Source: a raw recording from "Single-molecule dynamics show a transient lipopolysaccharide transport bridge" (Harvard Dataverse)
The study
The authors image single dye-labelled subunits of the lipopolysaccharide (LPS) transport machine (LptA, B, C, D or E) in bacteria, inferred to be live Escherichia coli. By general knowledge, these proteins carry LPS from the inner to the outer membrane. Some recordings are fast, for tracking; others are slower, for spot lifetimes.

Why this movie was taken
It is one of many lifetime recordings of labelled LptC, the inner-membrane-anchored subunit, in untreated cells, collected to measure how long spots last. Grey is labelled LptC (tag and exact dye unknown). It is TIRF, so only the side of each cell next to the coverslip is lit; cell outlines are not shown. Exposures are 500 ms with dark gaps between them. Shown are the first 150 of 197 frames, unevenly spaced (1.03-3.53 s, average 1.22 s), 0 to 182.1 s. There is no stimulus. The crop is a spot-rich 30.7 µm square (0.080 µm per pixel), lightly smoothed, with a static background subtracted and fixed contrast; the brightest objects saturate. Bleaching and drift are not corrected. Spots can also vanish by bleaching, blinking or leaving the lit zone; some may be dye stuck to the glass.

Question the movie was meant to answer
How long do individual LptC spots stay visible, and do they stay in place or move?

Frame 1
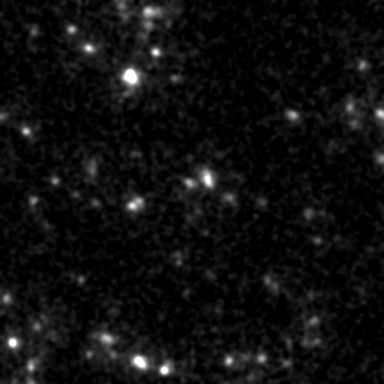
LptC is one link in the machine that carries LPS from the inner membrane, across the periplasm, to the cell surface. From other work, its single transmembrane helix associates with the ABC transporter LptB2FG, which uses ATP to extract LPS. LptC's periplasmic domain receives the lipid and passes it to LptA, which forms the bridge to LptD/E in the outer membrane. A bridged LptC should be held almost still, because outer-membrane proteins barely diffuse, whereas LptC outside a bridge should wander in the fluid inner membrane. Following spots over time therefore probes how long LptC stays in place, limited by the life of its dye.

At the start, many labelled LptC molecules already appear as compact, separate spots on the coverslip-facing side of the cells. A 500 ms exposure smears fast diffusers, so these molecules probably moved little during it. The faint haze around some groups could be mobile or out-of-focus LptC. Brightness varies widely: dim spots may be single molecules, while the saturated ones probably contain several labels or are dye on the glass. Two spots in the close-up lie under a micrometre apart, close enough to share a cell, though outlines are not shown. One frame cannot yet separate bridged LptC from slow unbridged LptC.

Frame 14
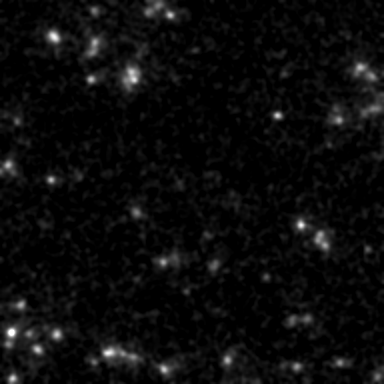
Most labelled LptC in these cells is not staying put: over 16 s the spots rearrange from one exposure to the next, yet remain in the same patches, as expected for an anchored protein wandering in the inner membrane of separate cells. In the lower-left group, a single dominant spot gives way within 5 s to several, then to a different arrangement. Spots shift by about a micrometre in 2-3 s, although neighbours are too crowded to prove each is the same molecule; blinking or exchange with the unlit side of the cell could also contribute.

A few copies already dwell. A central spot keeps within about 0.1 µm for the first 6 s, then is gone. Near the lower edge, two bright spots about 2.5 µm apart hold their places from about 8 to 15 s while dimmer neighbours come and go. Capture into a bridge would fit, as would several labels at one site or dye on the glass.

The brightest upper-left site also holds its place through 13 s, often with a close companion, then appears by 16 s as dimmer, neighbouring spots. Bleaching, departure of some LptC or dye loss from glass could explain this drop.

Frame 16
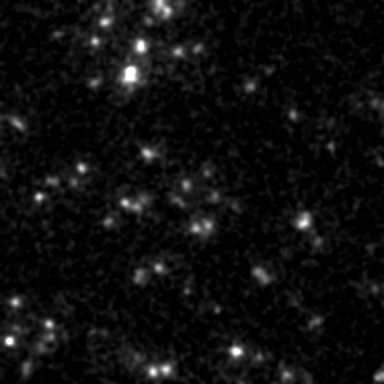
LptC continues to redistribute in the inner membrane, but some molecules stay put for at least 2 s. In the right-hand group, one spot holds within about 0.3 µm through 18 s while its neighbour fades almost in place. That would fit LptC held in a transport bridge, though slow free LptC or dye on the glass remain possible. Elsewhere LptC is mobile: near the lower edge, a row of spots becomes a faint curved streak at 17 s, probably molecules moving along a cell during the exposure.

The upper-left site regains saturating brightness at 17 s and keeps it at 18 s, so permanent bleaching or dye loss, suggested earlier, cannot alone explain its dimming. Reconverging LptC, blinking or a cell shifting in depth fit better.

Central cells gain several spots while the upper-right group loses most of its own. Probably LptC swaps between lit and unlit membrane, although local changes in focus could contribute.

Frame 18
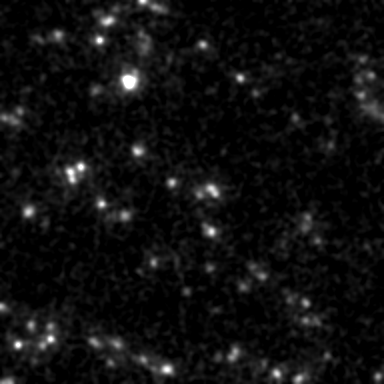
LptC is showing a mix of behaviours: some molecules dwell for seconds while others move on within one frame interval. A spot in the left-hand group keeps its position within about 0.1 µm across all three frames as neighbours rearrange around it, and a bright spot at the lower edge also stays nearly put. These could be bridged LptC, although replacement by another molecule or dye on the glass is not excluded. The lone central spot barely moves until 20 s, then shifts about 0.5 µm, as slow or briefly held LptC might.

The bright right-hand spot shifts by roughly half a micrometre and then leaves only a dim patch, which weakens the case for a lasting bridge there. The upper-left site becomes two-lobed at 20 s, then compact again and displaced about half a micrometre, favouring several labels rearranging locally over fixed dye.

In the upper-right group, a streak and then a curved set of spots return. So many reappearing together suggests the cell moved back into the lit zone, though lateral exchange remains possible; bleaching alone cannot explain the earlier loss.

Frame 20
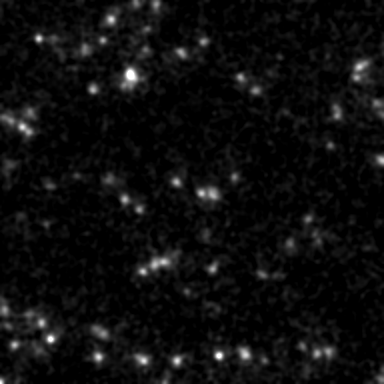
LptC keeps shifting between brief dwelling and movement, and some molecules start moving just after appearing held. The three tightly packed spots in the left-hand group are gone by 22 s, leaving a dim spot and haze. Three dyes bleaching together is unlikely, so lateral diffusion, or that cell lifting slightly out of the lit zone, fits better. A lone spot just above the group elongates into a faint smear at 22 s before disappearing, as expected if LptC moved during the exposure.

The bright lower-edge spot gives way to a curved streak at 22 s, then a row of discrete spots, weakening the earlier suggestion that it was lastingly bridged. In contrast, a spot in the lower-left group stays within about 0.1 µm in all three frames while neighbours rearrange, and a central one does the same while dimming; these are better candidates for bridged LptC, though dye on the glass is not excluded.

Below centre, one dim spot becomes a line of several roughly 3 µm long, probably LptC spread along a single cell.

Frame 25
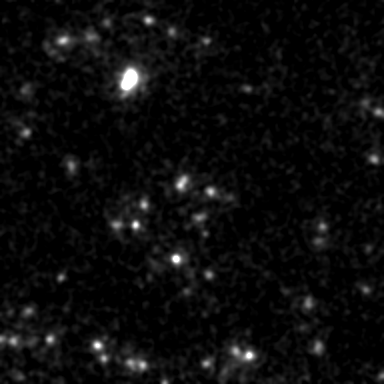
Held and mobile LptC molecules now sit side by side, some within the same patches. In the lower-edge group, one molecule, or a succession at one site, stays within about 0.1 µm from 26 to 29 s while its companion vanishes and returns nearby, so it may be bridged to the outer membrane. A dim spot below centre holds equally well throughout, although so fixed a signal could be dye on the glass.

The nearby line of spots blurs into one weak patch at 24 s, then becomes two sites about 1.7 µm apart. One wanders by only a few tenths of a micrometre and brightens at 29 s as the other is lost; slower motion during the exposure could concentrate its signal, and merging is unproven.

The fixed lower-left spot disappears at 27-28 s and returns in place, suggesting blinking and cautioning against reading every loss as LptC release. The upper-left site brightens and broadens, probably through regrouping labels or closer contact with the coverslip.

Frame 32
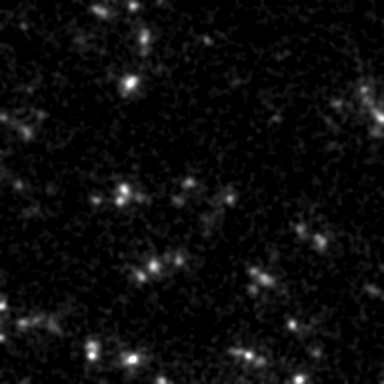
LptC now shows two clearly different residence behaviours. The lower-edge molecule considered as possibly bridged stays within about 0.1 µm in every exposure from 29 to 38 s, while the spots around it rearrange. With the previous interval, that makes roughly 12 s at one site, far longer than its mobile neighbours dwell. An outer-membrane-tethered bridge would explain this, although dye on the glass remains possible.

The dim, fixed spot below centre is still in place at 35 s but absent at 37 and 38 s. One-dye bleaching, release or detachment from the glass would all look like this.

Just above it, LptC appears as one spot, then two about 2.5 µm apart, a weak smudge, one spot again and finally a row of three about 3.3 µm long. These positions share a line, so LptC is probably moving within a single cell.

The upper-left site fades from 34 to 37 s, then partly recovers, again arguing against bleaching alone. Regrouping labels, blinking or cell movement in depth could contribute.

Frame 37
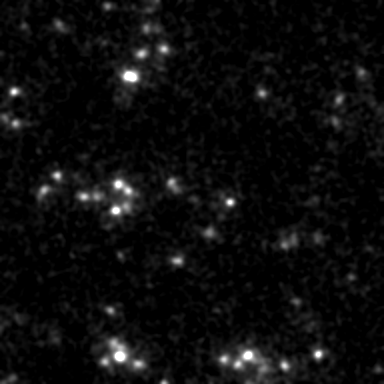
LptC keeps its two residence behaviours, and the strongest candidate for a bridged molecule lasts longer. The lower-edge spot stays within about 0.1 µm from 38 to 44 s, apart from a broadened, slightly shifted signal at 43 s. It remains sharp and nearly alone at 40 s, then has several neighbours by 44 s. That extends its stay to about 18 s, unless another LptC briefly replaced it; dye stuck to the glass remains possible.

The left-hand group instead fades at 39 s, nearly empties by 40-42 s, and returns as at least four spots by 44 s. Bleaching cannot explain this recovery. Mobile LptC probably re-entered the lit membrane, or the cell settled closer to the coverslip.

Below centre, the row of three becomes two spots, then one, then two about 3.4 µm apart, and again one. The same line and span recur, supporting LptC roaming within a single cell.

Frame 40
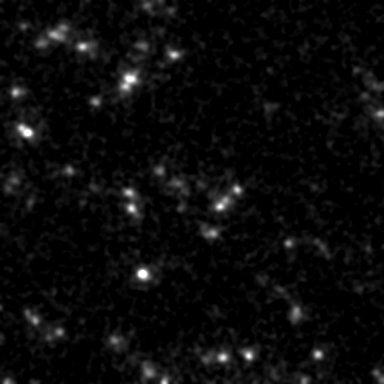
LptC stays mobile in most cells, but two lower-edge spots hold still. The long-followed candidate stays within about 0.2 µm from 44 to 48 s as its neighbours come and go, extending its apparent stay to about 22 s. A second spot, to its right, holds within 0.1 µm through all four exposures. Both fit bridged LptC, although dye on glass could also be this fixed.

Below centre, LptC appears at two sites about 3 µm apart at 45 s. By 46 s one has almost gone, while the other has shifted about 0.3 µm and brightened. It then stays within 0.1 µm to 48 s, brightening further. Probably LptC there slowed or a second copy joined it, but a change in depth could also brighten it.

The lone central LptC stays put to 45 s, shifts about 0.5 µm by 46 s, then gives way to a row 2 µm long. The lower-left cluster breaks into scattered, dimmer spots by 48 s; dispersal, bleaching or cell movement could contribute.

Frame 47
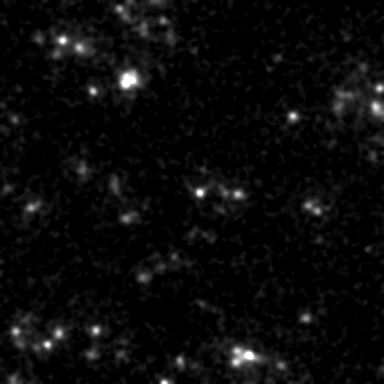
LptC is still sorting into a held minority and a mobile majority, and this interval shows a held spot both starting and ending. The long-followed lower-edge spot stays within about 0.1 µm in every exposure to 56 s while its neighbours rearrange, stretching its apparent stay to about 30 s. Its right-hand partner holds until 51 s, is dim and displaced at 54 s, then is gone by 55 s; release or bleaching would both fit.

On the right, a faint smear and then a dim spot precede a sharp one at 50 s, which keeps its position to 56 s. A wandering LptC may have been captured into a bridge there, though blinking on or dye landing on the glass is possible.

Below centre, the bright spot that seemed to settle at 46-48 s did not stay. LptC there appears up to 2 µm away by 51 s, is back at the old site at 54 s, then spreads into a dim row, so that pause was probably transient, within one cell.

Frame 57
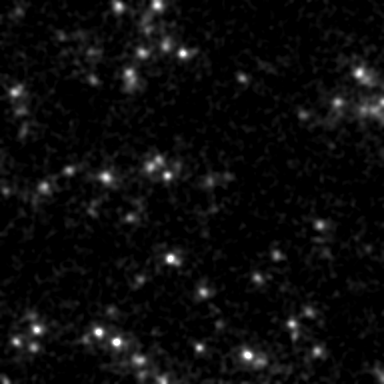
LptC is still split between a held minority and a mobile majority, and the longest-held candidate persists. The lower-edge spot stays within about 0.1 µm from 56 to 68 s while companions come and go, extending its apparent stay to about 42 s. That suits a stable bridge, but dye on the glass would do the same.

A new held spot starts in the lower-left group by 59 s and keeps its place to 68 s. A neighbour about 1.3 µm away also stays put from 59 to 62 s but is gone by 66 s. The survivor argues against that whole region leaving the lit zone; release or bleaching fits better. The right-hand spot shifts about 0.3 µm and brightens at 60 s, perhaps because a second copy lies beside it, dims by 62 s, is back near its old place at 63 s and is lost by 65 s. The earlier case for capture neither gains nor fails, as release and bleaching look alike.

Below centre, one or two spots become a row of several near 64 s, then at 65 s a narrow streak about 4 µm long along the same line, then haze, then a sharp spot. Crossing that length in 500 ms seems too fast for one membrane protein, and the row just before it supports several copies moving along one cell.

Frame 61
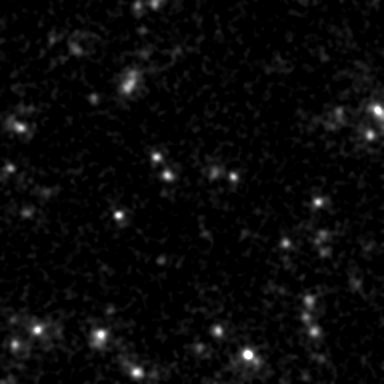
LptC stays held at a few sites while most copies keep roaming. The longest-followed lower-edge spot keeps its place within about 0.1 µm through 73 s, stretching its apparent stay to about 47 s. A companion about 0.9 µm away dwells from 70 to 72 s, then leaves. The lower-left spot also stays fixed, for at least 14 s, and one in the left-hand group holds from 68 to 73 s as its neighbours vanish and return. All three fit bridged LptC, though dye on the glass remains possible.

About 4 µm left of the long-followed site, another spot stays put but dims from 71 s. A single dye would usually bleach in one step, so several labels or a change in depth may be involved.

Near the lower-left group, two spots give way to one saturated spot at 71 s, which nearly disappears at 72 s and recovers by 73 s. Recovery argues against bleaching alone; mobile copies probably regrouped, with blinking or depth changes also possible.

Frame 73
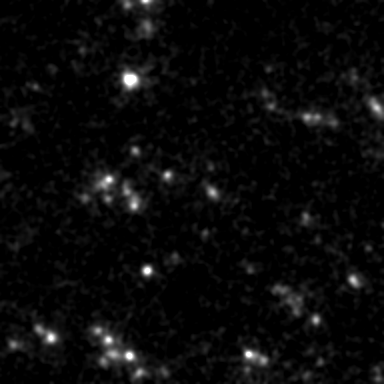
LptC is still mostly mobile, but three copies stay held through much or all of this interval. The long-followed lower-edge spot keeps within about 0.15 µm in every exposure, extending its apparent stay to about 62 s. A spot just above centre, the same one that held from 68 to 73 s, does likewise while companions appear, spread and leave around it, so its apparent stay is now about 20 s. Both fit bridged LptC, although dye on the glass could be this fixed.

The lower-left spot held since 59 s stays within 0.1 µm to 84 s, then drops in a single interval. A spot of roughly half the brightness remains about 0.3 µm away at 86-88 s, while a brighter one lies about 1.2 µm off. One of two close labels may have bleached or left, exposing its partner; release, or arrival of another LptC, would look similar.

Left of centre, a lone spot gives way to a shifting cluster, five or more by 86 s, within which one spot keeps its place from 83 s on. LptC probably entered lit membrane there, or the cell settled closer to the glass, and one copy was held. The upper-left site nearly fades at 86 s but saturates at 88 s, again arguing against bleaching alone.

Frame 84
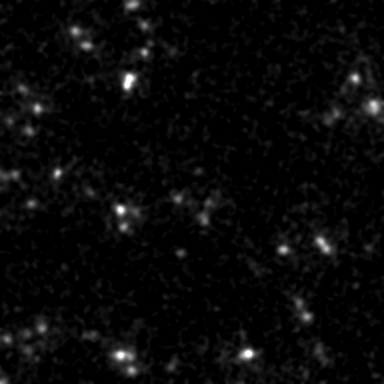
LptC still splits into a held minority and a roaming majority, and the longest-held site outlasts everything around it. The long-followed lower-edge spot stays within about 0.2 µm in every exposure to 101 s, for an apparent stay of about 75 s. It brightens and broadens at 95 s, probably because another copy passed close by. A stable bridge, successive LptC at one site or dye on the glass could all persist this long. The dimmer lower-left spot exposed at 86 s also stays within about 0.1 µm to 101 s, a second long stay.

The central spot held for more than 20 s is gone by 90 s, although a held spot about 5 µm to its left lasts to 92 s, so a common change in depth is unlikely. Its site lights again at 96-99 s, within about 0.3 µm. Blinking, or another LptC reusing the site, would explain that better than permanent bleaching of one dye. Near the top, two spots about 2.3 µm apart hold their places from about 96 s.

In the lower-left cell, several spots give way to one saturated spot at 90 s, then three, then only dim signal at 95 s, and bright spots return. The far-left patch, mostly haze at 88 s, holds several compact spots by 101 s. Such recovery fits mobile LptC re-entering lit membrane, or cells settling closer to the coverslip.

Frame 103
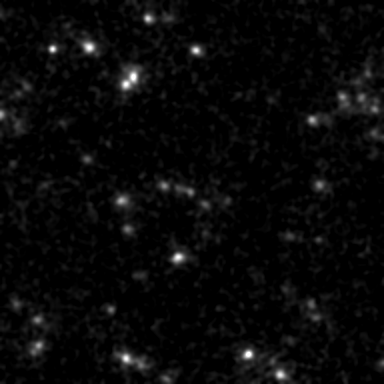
LptC stays mostly mobile, while the longest-held lower-edge copy remains in place as a new held site appears. The lower-edge spot keeps within about 0.2 µm through 125 s, for an apparent stay of about 99 s, broadening at 121 s probably as another copy passed. Such persistence through repeated exposures makes one dye on one bridged LptC less certain; several labels, replacement or dye on the glass also fit.

Near the top, right of the saturated upper-left site, a spot appears by 106 s and stays within about 0.1 µm to 125 s. Wandering LptC may have been captured there, although blinking on or dye landing on glass would look similar. The dim lower-left spot present since 86 s holds within about 0.1 µm to 122 s, an apparent stay of about 36 s, then is gone.

The saturated site itself dims at 109 and 117 s but recovers each time, so bleaching alone cannot explain it. The bright lower-left cell spreads its LptC into a row, nearly empties at 117 s and refills by 121 s. Since the lower-edge spot stays sharp, whole-field defocus is unlikely; local cell movement or exchange with unlit membrane fits better.

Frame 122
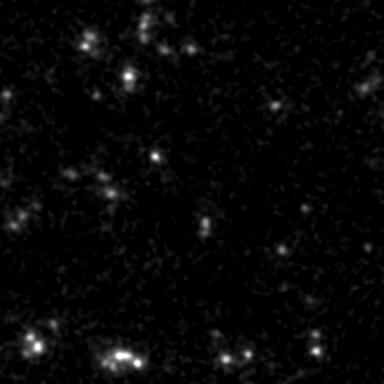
LptC stays mostly mobile, with the oldest held site still occupied but losing part of its signal. The long-followed lower-edge spot keeps within about 0.1 µm to 148 s, for an apparent stay of about 122 s. Between 141 and 142 s it loses at least a quarter of its brightness in one interval, without moving, and stays at the lower level. A single step of this kind suggests that more than one label sat there and one bleached or left; an immobile cluster of LptC, or dye on the glass, would both behave this way.

The held spot near the top is gone by 128 s. Spots seen at 141 and 148 s lie about 0.4 µm from its old site, so other copies probably arrived, after release or bleaching. In the lower-left group, another spot holds within about 0.1 µm through most of this interval.

Below centre, a sharp spot alternates between two regions 3-4 µm apart, as if LptC visits separate parts of one cell. Repeated crossings in 3-4 s would be fast for a membrane protein, so different copies brightening in turn are likelier.

The group left of the long-held copy vanishes at 128 s, returns as one bright spot, and forms a cluster about 3 µm long by 148 s. Bleaching cannot explain this gain; lateral exchange or closer cell contact could.

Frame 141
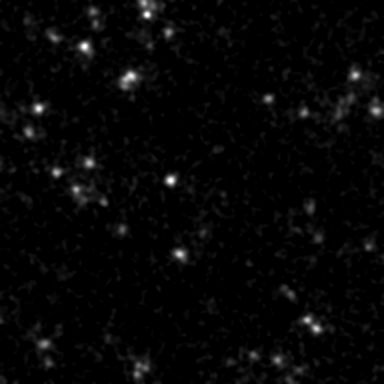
The longest-held LptC site finally empties while the mobile majority keeps roaming. The lower-edge spot stays within about 0.1 µm and at steady brightness to 159 s, an apparent stay of about 133 s, then is dark at 160 s, one interval later. After the single dimming step at 142 s, this abrupt loss without fading or shifting looks most like the last label at a fixed site bleaching or detaching; release from a bridge within one interval is also possible. At 164 s a spot lies about 1 µm away and by 171 s a dim one about 0.5 µm from the old site, so LptC still visits nearby. Whole-field drift is unlikely, because a dim spot near the right edge reappears in place.

The cluster to its left becomes one saturated spot at 152 s, is nearly gone at 155 s, and is bright again by 157 s before fading at 159 s. The return rules out bleaching of all its dyes; regrouping, blinking or a cell lifting slightly fits.

Below centre, one site lights at about 153 s, is nearly dark at 159 s, then is occupied again within about 0.1-0.2 µm from about 161 to 171 s. Blinking of a held LptC is plausible, though successive copies could revisit the site.

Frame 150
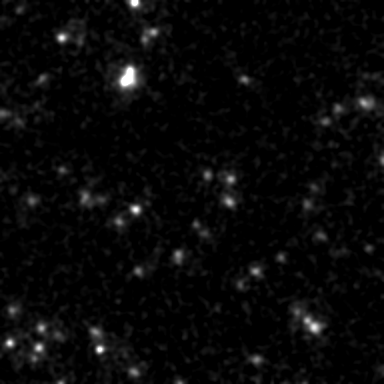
LptC ends the movie still split between a few held copies and a roaming majority. The below-centre site stays within about 0.2 µm to 182 s, an apparent stay of about 20 s since it last went dark, or about 30 s counting its earlier spell. Its brightness falls and recovers in place, suggesting blinking of a held LptC or a second copy coming and going; depth changes could do the same.

Near the lower edge, a new spot appears by 174 s and keeps within about 0.1 µm in most exposures to 182 s as companions 2-3 µm away rearrange. On the lower right, another spot, present since about 164 s, keeps within about 0.1 µm in most exposures to 182 s with a second signal about a micrometre away. LptC captured into bridges would fit, as would blinking on or dye landing on the glass.

The lower-left group empties by 176 s, then regains at least five spots by 182 s, while the upper-left site dims at 174-175 s and saturates again. Bleaching has therefore not removed the mobile pool, but it has probably thinned it: visible spots per exposure are down by more than a third from the first 30 s. Spot lifetimes therefore mix binding, exchange with unlit membrane, cell movement and dye behaviour; steady position alone cannot prove a bridge.

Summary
From other work, LptC takes LPS from the LptB2FG transporter in the inner membrane and hands it to LptA, which bridges the periplasm to LptD/E. LptC in a bridge should be nearly still, whereas unbridged LptC should wander; another outer-membrane protein, FepA, keeps within about 0.2 µm [PMC5147803]. In this unstimulated movie, most LptC spots shifted, smeared or vanished within one or a few exposures, but stayed within cell-sized patches. A minority held their positions for tens of seconds: one lower-edge site from about 25 to 159 s, lower-left sites from 58 to 84 s and, about 0.3 µm away and dimmer, from 86 to 122 s, and a site near the top from 106 to 125 s. The longest-held site lost at least a quarter of its signal in one step at 142 s and the rest in one step at 160 s. A streak at 65 s, preceded by a row of spots, probably came from several LptC moving along one cell. Some patches nearly emptied and refilled, as on the left at 39-44 s and lower left at 176-182 s, so mobile copies probably exchanged with unlit membrane, or cells moved in depth. The mixture of held and mobile spots persisted to 182 s, but visible spots per exposure fell by about 37% between the first and last 30 s, most simply through bleaching, although a focus change could contribute.

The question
Partly. LptC does both. About three-quarters of bright tracks last a single exposure and about 95% no more than three (under 4 s), while a few stay within 0.1-0.2 µm for roughly 12-36 s, and one site for about 133 s. Spots reappear within 0.2 µm of an earlier one, above the local chance level, for about 20% at 1.2 s, 8% at 7 s and 3% at 29 s: a fast loss with a small slow tail. The dim right-edge spot moves less than about 0.1 µm over the movie, so drift is negligible. The longest-held site is a poor example of a bridge: its two-step loss suggests several labels at a fixed point. In a replicate of the same strain with cell outlines, the longest-lived fixed spot, over 80 s, lay outside any cell and was equally bright and sharp, whereas spots held on cells lasted about 16 s; in a second replicate most long stays came from one unusually bright cell. The shorter stays are therefore the better bridge candidates. Other work reports that LPS binding lengthens the bridge's lifetime in living cells [PMC12498426], so a bridge is not permanent. These are apparent lifetimes: bleaching, blinking, replacement, depth changes and dye on glass are not separated, and crowding breaks identities. The movie alone gives no bound lifetime and does not prove bridging.

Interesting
1. LptC spots below centre recur about 3-4 µm apart (44, 45, 134-148 s), which could suggest retention at cell ends. Replicates with outlines argue against a general preference: in seven isolated rods, some 560 detections were spread nearly evenly along the cell. Two favoured places within one cell are the safer reading. Confidence is low for this movie, where outlines are missing; mapping spots onto outlines here would test it.

2. Some sites are reoccupied. A central site held from 67 to 89 s lights again at 96-99 s within 0.3 µm, and a lower-left one at 23 s returns in place at 29 s after two dark exposures. A right-hand site bright at 0 s is bright again at 50-63 s within about 0.1 µm. Across the field, returns within 0.2 µm remain about 2 points above the local chance level even 85-120 s later. Stable outer-membrane docking points could recapture LptC, but blinking dye on glass is equally plausible. Confidence is low; two-colour imaging with LptD, and unlabelled-strain controls, would help.

3. The upper-left site stays very bright, repeatedly dimming and recovering while its lobes rearrange. Several labels are likely (moderate confidence), and one replicate contains a cell of the same kind, crowded with bright LptC for the whole recording, so heavily labelled cells may be a recurring minority. Whether this reflects a functional cluster, an aggregate or an unhealthy cell is unresolved. Bleaching-step counting, a viability dye and a bridge-defective LptC could distinguish these.

